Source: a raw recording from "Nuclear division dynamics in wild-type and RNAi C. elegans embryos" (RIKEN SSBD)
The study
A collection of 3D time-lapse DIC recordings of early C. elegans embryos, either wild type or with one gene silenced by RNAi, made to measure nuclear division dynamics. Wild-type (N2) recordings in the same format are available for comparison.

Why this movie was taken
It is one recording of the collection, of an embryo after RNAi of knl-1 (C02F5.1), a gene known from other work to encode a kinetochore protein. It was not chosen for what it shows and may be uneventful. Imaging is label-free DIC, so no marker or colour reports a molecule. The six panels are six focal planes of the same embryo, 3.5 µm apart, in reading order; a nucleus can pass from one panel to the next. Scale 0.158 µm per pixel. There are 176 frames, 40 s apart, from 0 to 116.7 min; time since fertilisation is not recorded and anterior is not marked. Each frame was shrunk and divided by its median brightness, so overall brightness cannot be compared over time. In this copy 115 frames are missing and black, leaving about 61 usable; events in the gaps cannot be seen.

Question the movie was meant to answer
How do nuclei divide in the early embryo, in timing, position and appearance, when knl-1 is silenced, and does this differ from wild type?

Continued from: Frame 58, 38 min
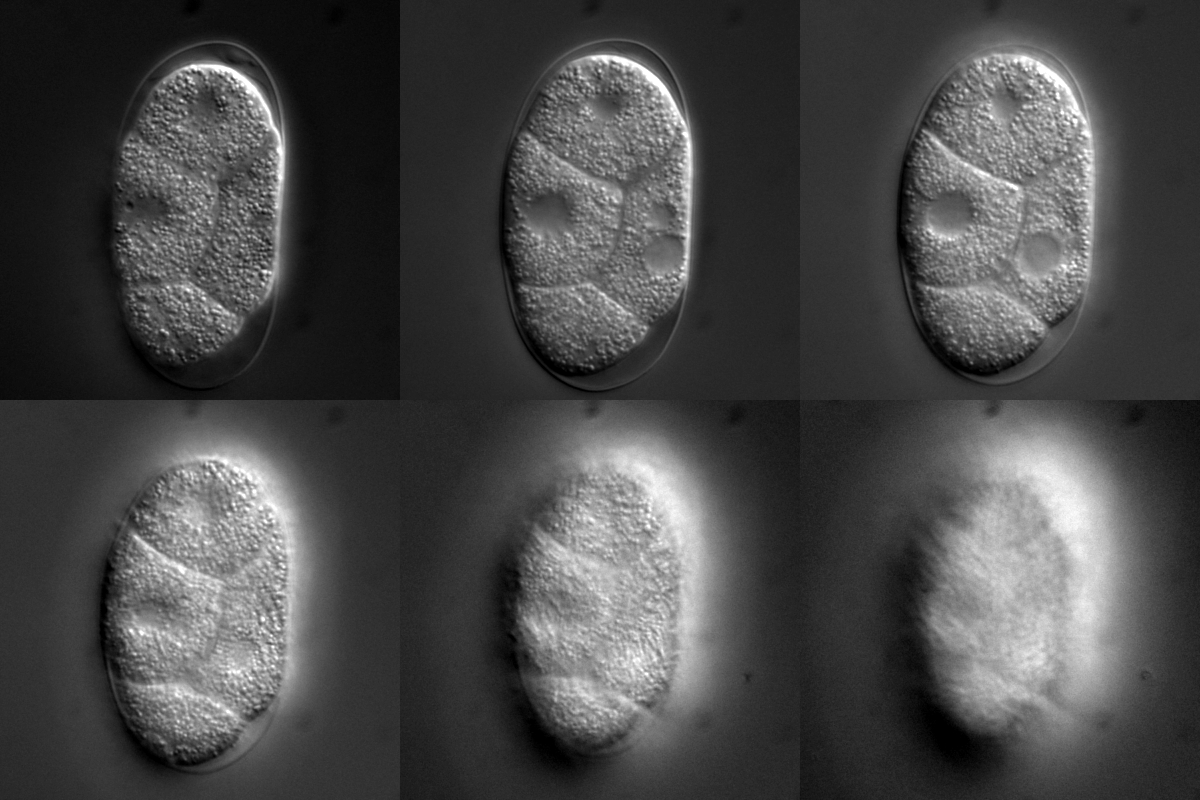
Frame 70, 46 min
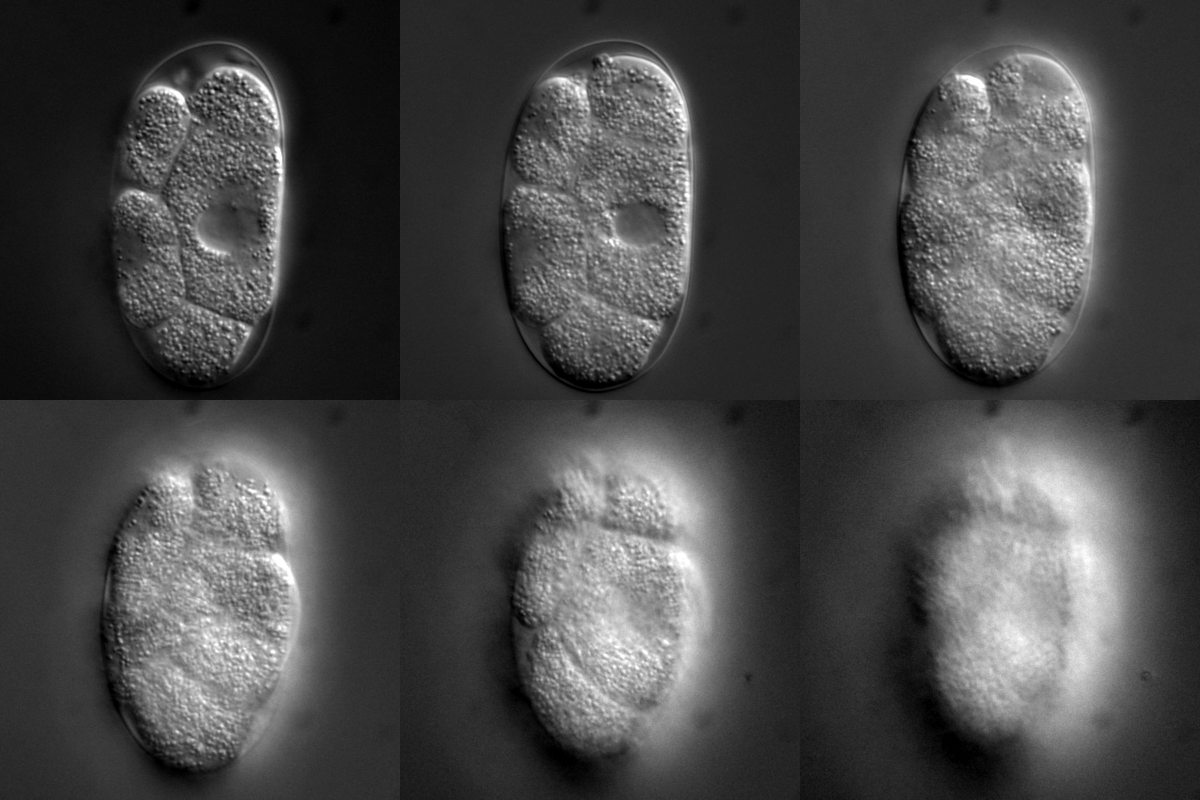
Both AB daughters have probably divided between 41 and 46 min, while EMS and P2 remain undivided, so the wild-type order persists. At least two smaller cells now lie along the flank that ABa and ABp occupied, and deeper planes show further boundaries and anterior notches. The divisions themselves fell in the gap, and I cannot outline every granddaughter or its nucleus. ABa's small, irregular nuclear area apparently did not prevent cleavage, consistent with furrowing being less dependent on accurate segregation than nuclear reformation is.

By 41 min EMS had extended forward beside ABa, and by 46 min it reached near the anterior pole in the upper planes. Its nucleus also moved to shallower planes, so the embryo probably rolled while EMS spread.

EMS's clear zone has grown from about 6 µm to an oval roughly 9 µm long. Its sharp border favours an intact prophase nucleus; excess chromatin or fusion with its smaller neighbour could contribute. That second area is no longer distinct, so its fate is unresolved.

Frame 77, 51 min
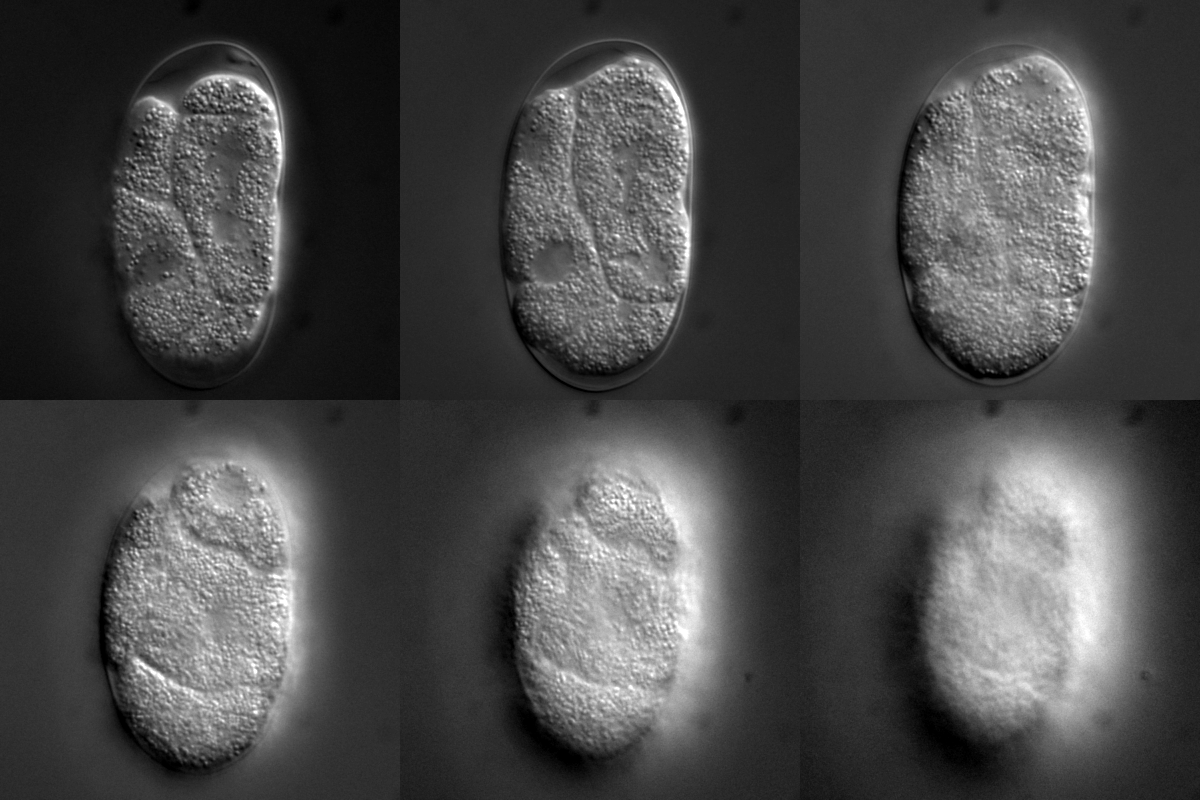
EMS is in anaphase and beginning cytokinesis along the embryo's long axis. Its large oval nucleus has lost its sharp border, supporting the earlier prophase reading. Two vague clear zones lie one anterior to the other, about 12–13 µm apart, and a third lies further posterior, one plane deeper and still inside EMS, about 18 µm from the anterior one. The outer two are probably the spindle poles, and the middle one may be spindle cytoplasm or chromatin left between them. In wild type, P2 signalling orients EMS this way to produce MS and E. Within a minute the notch in EMS's free side deepens into a clear furrow, but no wall crosses the cell. Anaphase onset fell in the gap, and chromosome separation is unresolved.

The AB granddaughters are back in interphase. The posterior flank cell now holds a distinct clear nucleus about 6 µm across, and a smaller, less distinct clear area lies in the deeper anterior cell. Others show no clear nucleus, which fits unequal chromatin inheritance but could reflect depth.

P2 appears undivided and has broadened against its neighbours; no nucleus is distinct within it.

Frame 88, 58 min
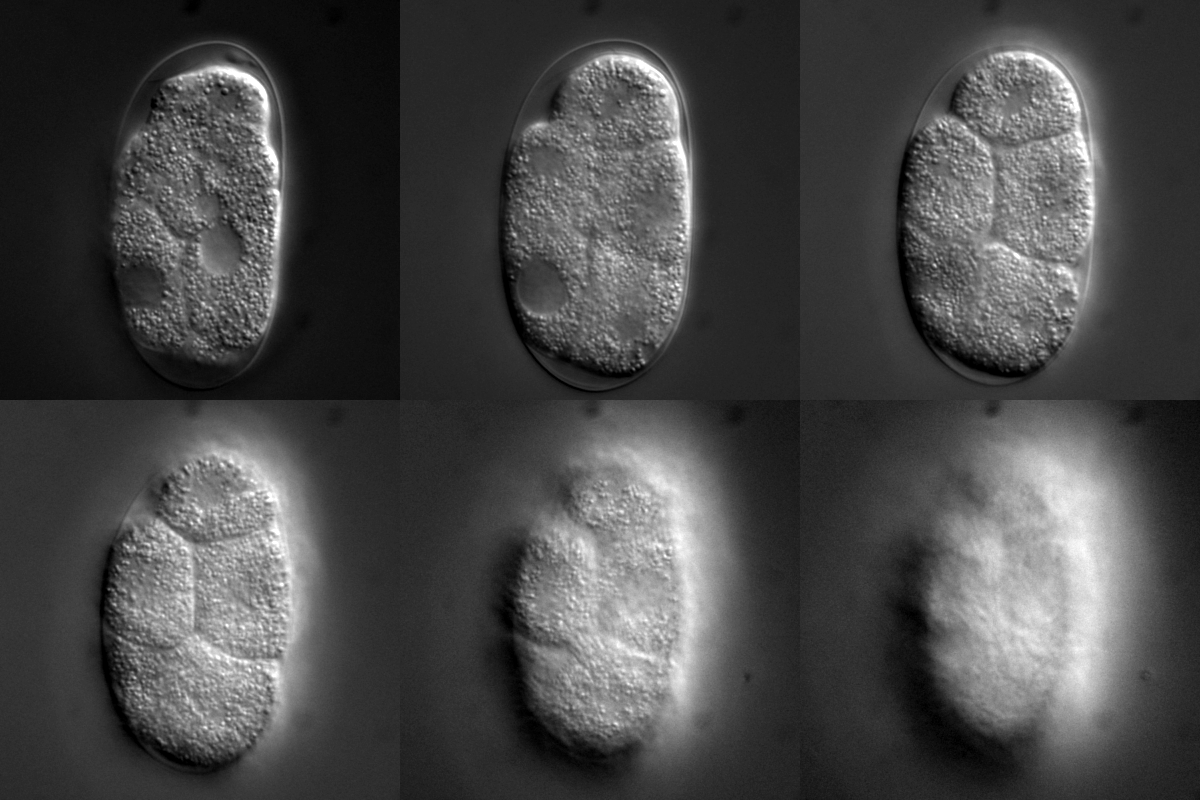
EMS has cleaved, or nearly so, and is rebuilding interphase nuclei, but its chromatin again looks unevenly packaged. At 52.7 min a deep furrow pinched EMS from both sides into anterior MS and posterior E, and a granule-free zone ran through the constriction where the middle zone had been. This could be chromatin trapped in the cleavage plane, as expected when kinetochores cannot pull it to the poles, though midzone cytoplasm is also granule-poor. By 58 min a crisp clear oval, about 6 by 8 µm, lies just posterior to that site and abuts a smaller disc about 4 µm across. Both exclude granules cleanly, favouring enclosed nuclei over asters. A curved boundary reaches the junction between them, so the small one may belong to MS, but I cannot follow it past the nuclei. No matching large nucleus is visible where MS should be, though depth could hide it.

The posterior flank AB granddaughter's nucleus has grown from about 6 to 8 µm with a crisp edge, consistent with continued import before its next mitosis.

Deeper, a wall along the long axis now divides the region between the anterior and posterior cells, which looked undivided at 51 min. A new AB division or cell rearrangement could explain it. P2's division remains unconfirmed.

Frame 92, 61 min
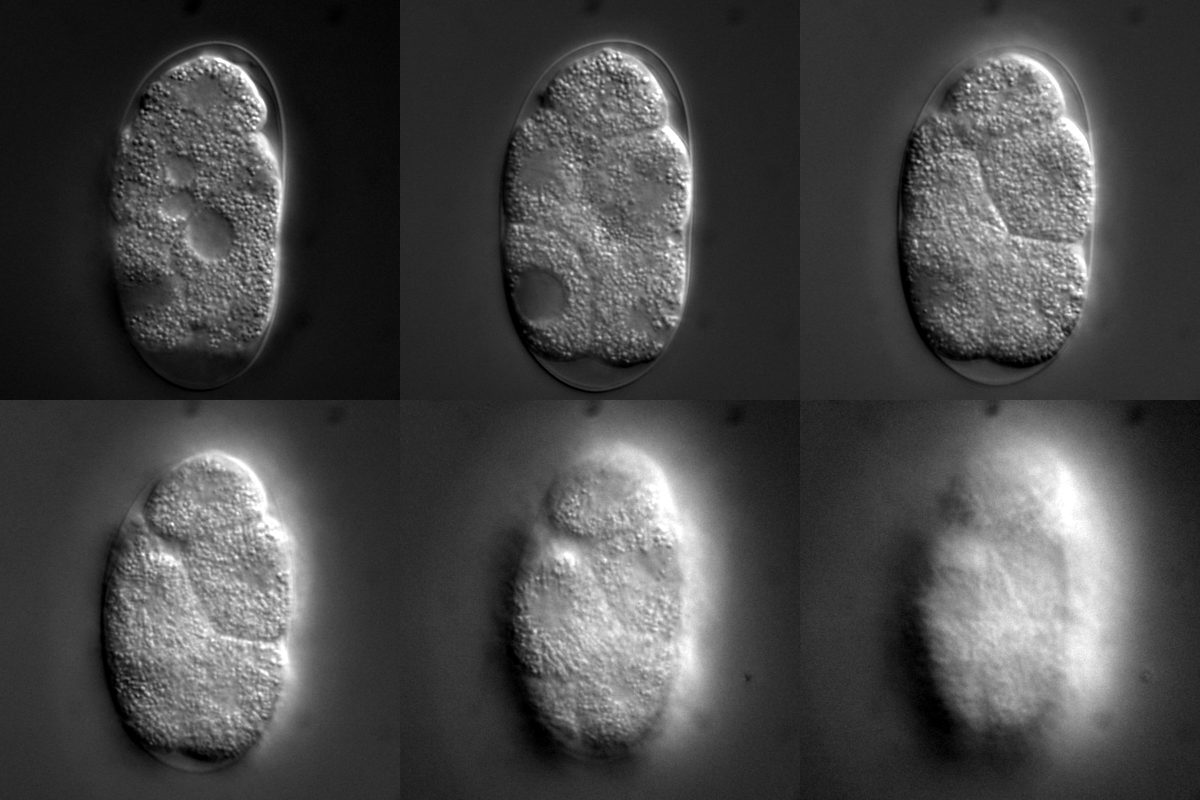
The embryo's cells are changing shape and contacts while several remain in interphase. In the deeper planes, the wall along the long axis tilts obliquely as the cell on one side extends beneath the anterior cell and its neighbour narrows anteriorly. This shows active rearrangement, although a division before 58 min remains possible. The boundary between that narrowing cell and the posterior region fades by 61 min. Most simply, the wall has tilted or left focus; regression of an incomplete cleavage is possible, but unproven.

The posterior surface develops a small dent at 59 min, which becomes a clear notch by 61 min. This could be P2 starting cytokinesis, or existing neighbours rounding apart; no complete new wall is visible.

The presumed E nucleus stays crisp at about 6–7 µm, while two smaller clear discs now lie anterior to it. This strengthens the case for chromatin packaged into multiple nuclei after knl-1 RNAi, though some may belong to MS. The posterior flank nucleus, about 8 µm wide, remains intact.

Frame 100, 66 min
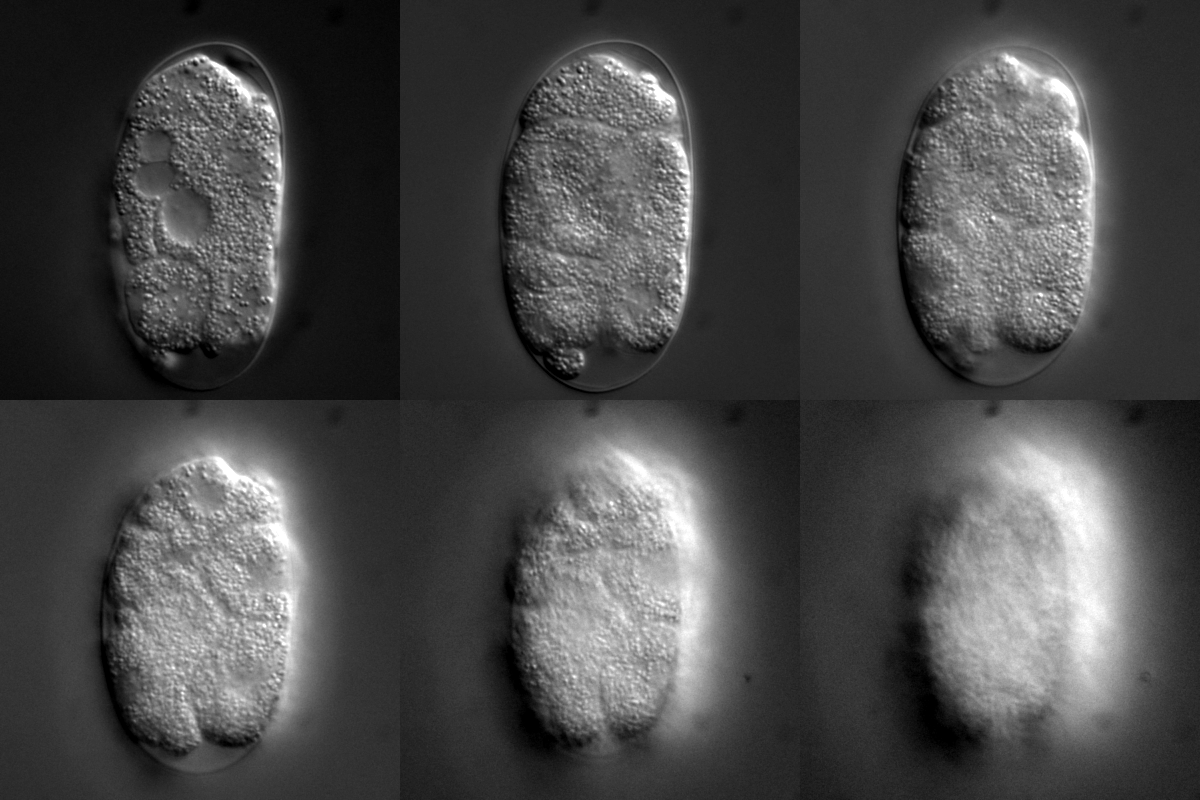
The AB granddaughters have probably entered mitosis, and at least some have probably cleaved, while the presumed EMS descendants stay in interphase, as in the normal order. The posterior flank nucleus, about 8 µm across at 61 min, has gone by 63 min, leaving a vague clear zone in a shallower plane, which suggests envelope breakdown; by 66 min that cell is still rounded. The rounded anterior lobe has flattened and become knobbly, and the long oblique wall deeper down has given way to shorter boundaries, as expected when rounded cells cleave and respread. I cannot trace individual daughters, and no chromosomes are resolved.

The three presumed E/MS nuclei now form a touching chain. The large one has grown to about 7.5 µm, and the smaller two have swollen to about 5 µm, supporting enclosed, importing nuclei. From 63 to 66 min a short wall runs from the flank-cell contact along the large nucleus and ends where it meets the middle one. This is probably the MS–E cleavage wall, which would place the large nucleus in E and the other two in MS. No wall is seen passing between the touching nuclei, so cleavage may have stalled there.

The posterior notch has deepened into a cleft, and a granular body about 5 µm wide protrudes beside it, perhaps a bleb or small cell. Neither proves P2 division.

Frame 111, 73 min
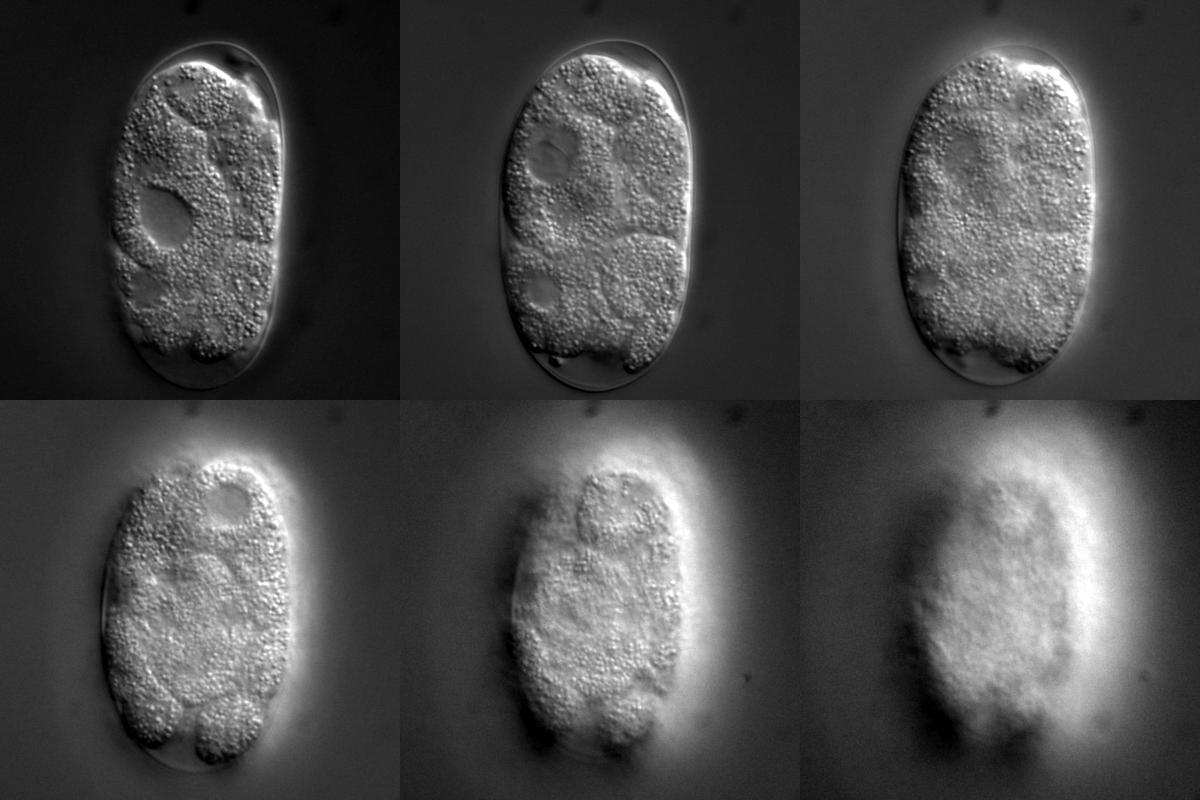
The AB descendants have probably re-entered interphase after the division inferred at 66 min. Walls that were faint are now curved and distinct, and a deeper anterior cell holds a sharp round nucleus about 6 µm across, as expected from fresh import into a rebuilt envelope.

The presumed E/MS group still seems to be in interphase. Its large nucleus is now an oval averaging about 8 µm, probably approaching its next mitosis. Just deeper and anterior, the two smaller nuclei are pressed together with a sharp line between them. The short wall that ended at the chain until 66 min is gone by 68–71 min, and one outline now seems to enclose all three nuclei. The MS–E furrow has probably regressed, leaving one multinucleate cell, although the wall could have tilted out of view. Chromatin in the cleavage plane could cause this: in other C. elegans embryos, unresolved bridges can make cytokinesis fail and leave binucleate cells (PMC5820297).

At the posterior, two rounded lobes now have curved walls in a deeper plane, so the cleft separates real cells, and a nearby flank cell shows a new nucleus 4–5 µm wide. P2 has probably divided, though its daughters cannot be traced. Two granular bodies protruded there at 68 min and have nearly gone by 73 min, favouring blebs.

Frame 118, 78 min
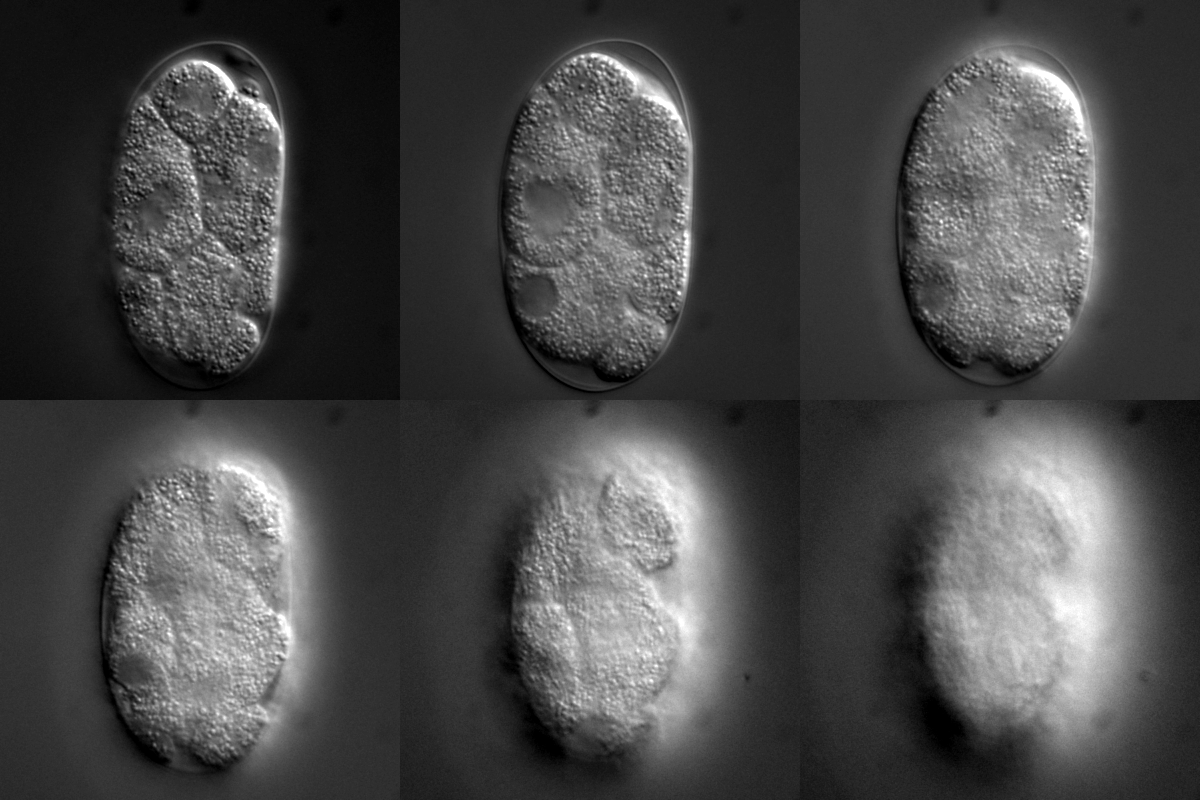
The presumed E/MS cell has probably entered mitosis. Its large nucleus, crisp at 73 min, has been replaced about one plane deeper by a clear zone of similar width with a fuzzy, scalloped edge and granules crowding around it, suggesting envelope breakdown and spindle assembly. The two smaller nuclei are no longer distinct, so their chromatin may have joined the same mitotic region, though depth could hide them. The cell has rounded posteriorly, giving it a sharp curved wall against its neighbour, but I still see no wall dividing it internally. This favours one multinucleate cell; anaphase is not visible.

The posterior flank cell remains in interphase: its nucleus has grown from 4–5 to about 6 µm and keeps a crisp edge, consistent with import.

The deep anterior cell has lost its distinct nucleus and rounded away from its neighbours, opening a cleft. Mitotic entry is likely, but rearrangement is possible. Division is not established in either cell.

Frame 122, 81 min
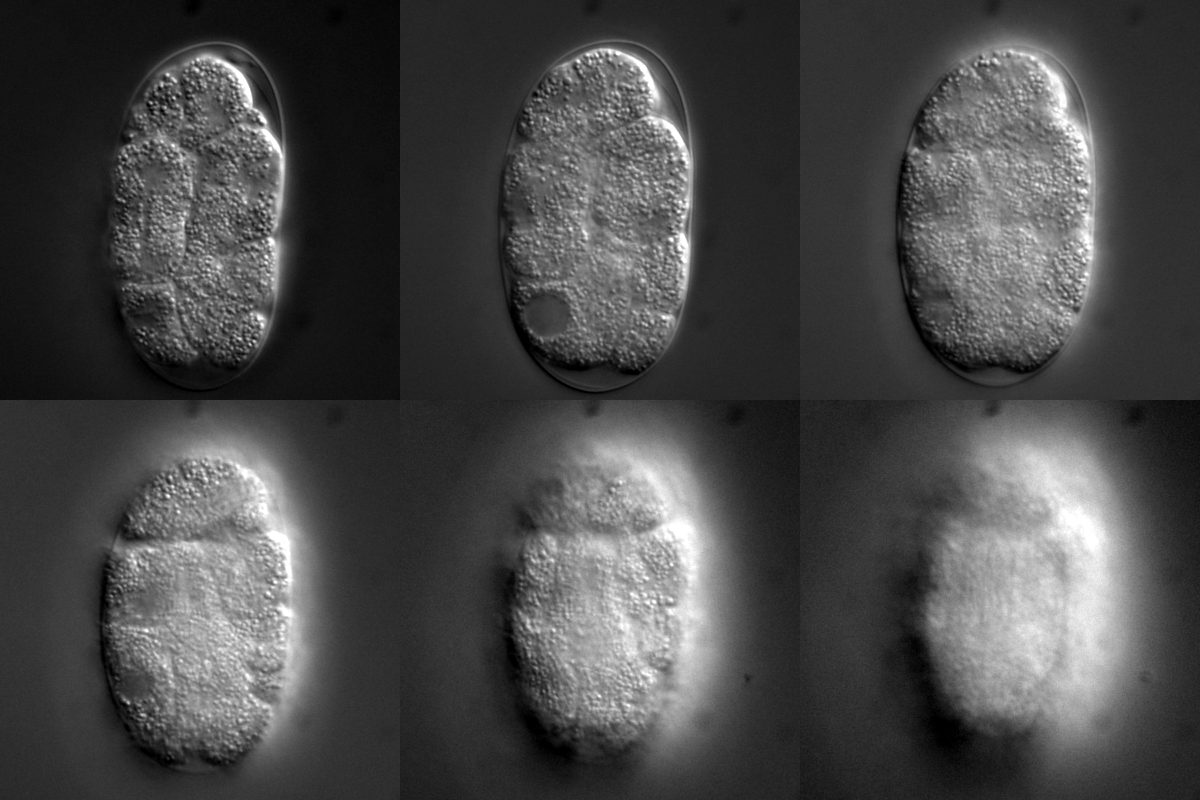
Mitosis is advancing in the presumed E/MS cell, while neighbouring cells rearrange quickly. At 79 min its clear zone loses its remaining edge and granules move in, supporting the envelope breakdown suggested at 78 min. At the same time a sharp transverse wall appears just anterior to it, cutting the mitotic cell off from a tapered mass that shows no nucleus in this plane. This may be a neighbour exposed as the mitotic cell rounds, or part of the former E/MS cell. The mitotic cell then changes from rounded to long and box-like along the embryo's axis, perhaps as its spindle elongates. By 81 min only vague clear patches remain. A lengthwise line in the shallowest plane could be a new wall or an overlapping neighbour, so neither its cytokinesis nor segregation is established.

Deeper, the boundary behind the anterior cell swings from oblique to transverse within about three minutes, and that cell becomes a cap across the embryo. Mitotic elongation could drive this, as could neighbours pushing forward or embryo rolling. New scallops along the opposite flank suggest cells rounding or cleaving, consistent with another AB round, but daughters cannot be traced.

The posterior flank cell stays in interphase: its nucleus remains crisp and has grown slightly beyond 6 µm. Mitosis is therefore still asynchronous.

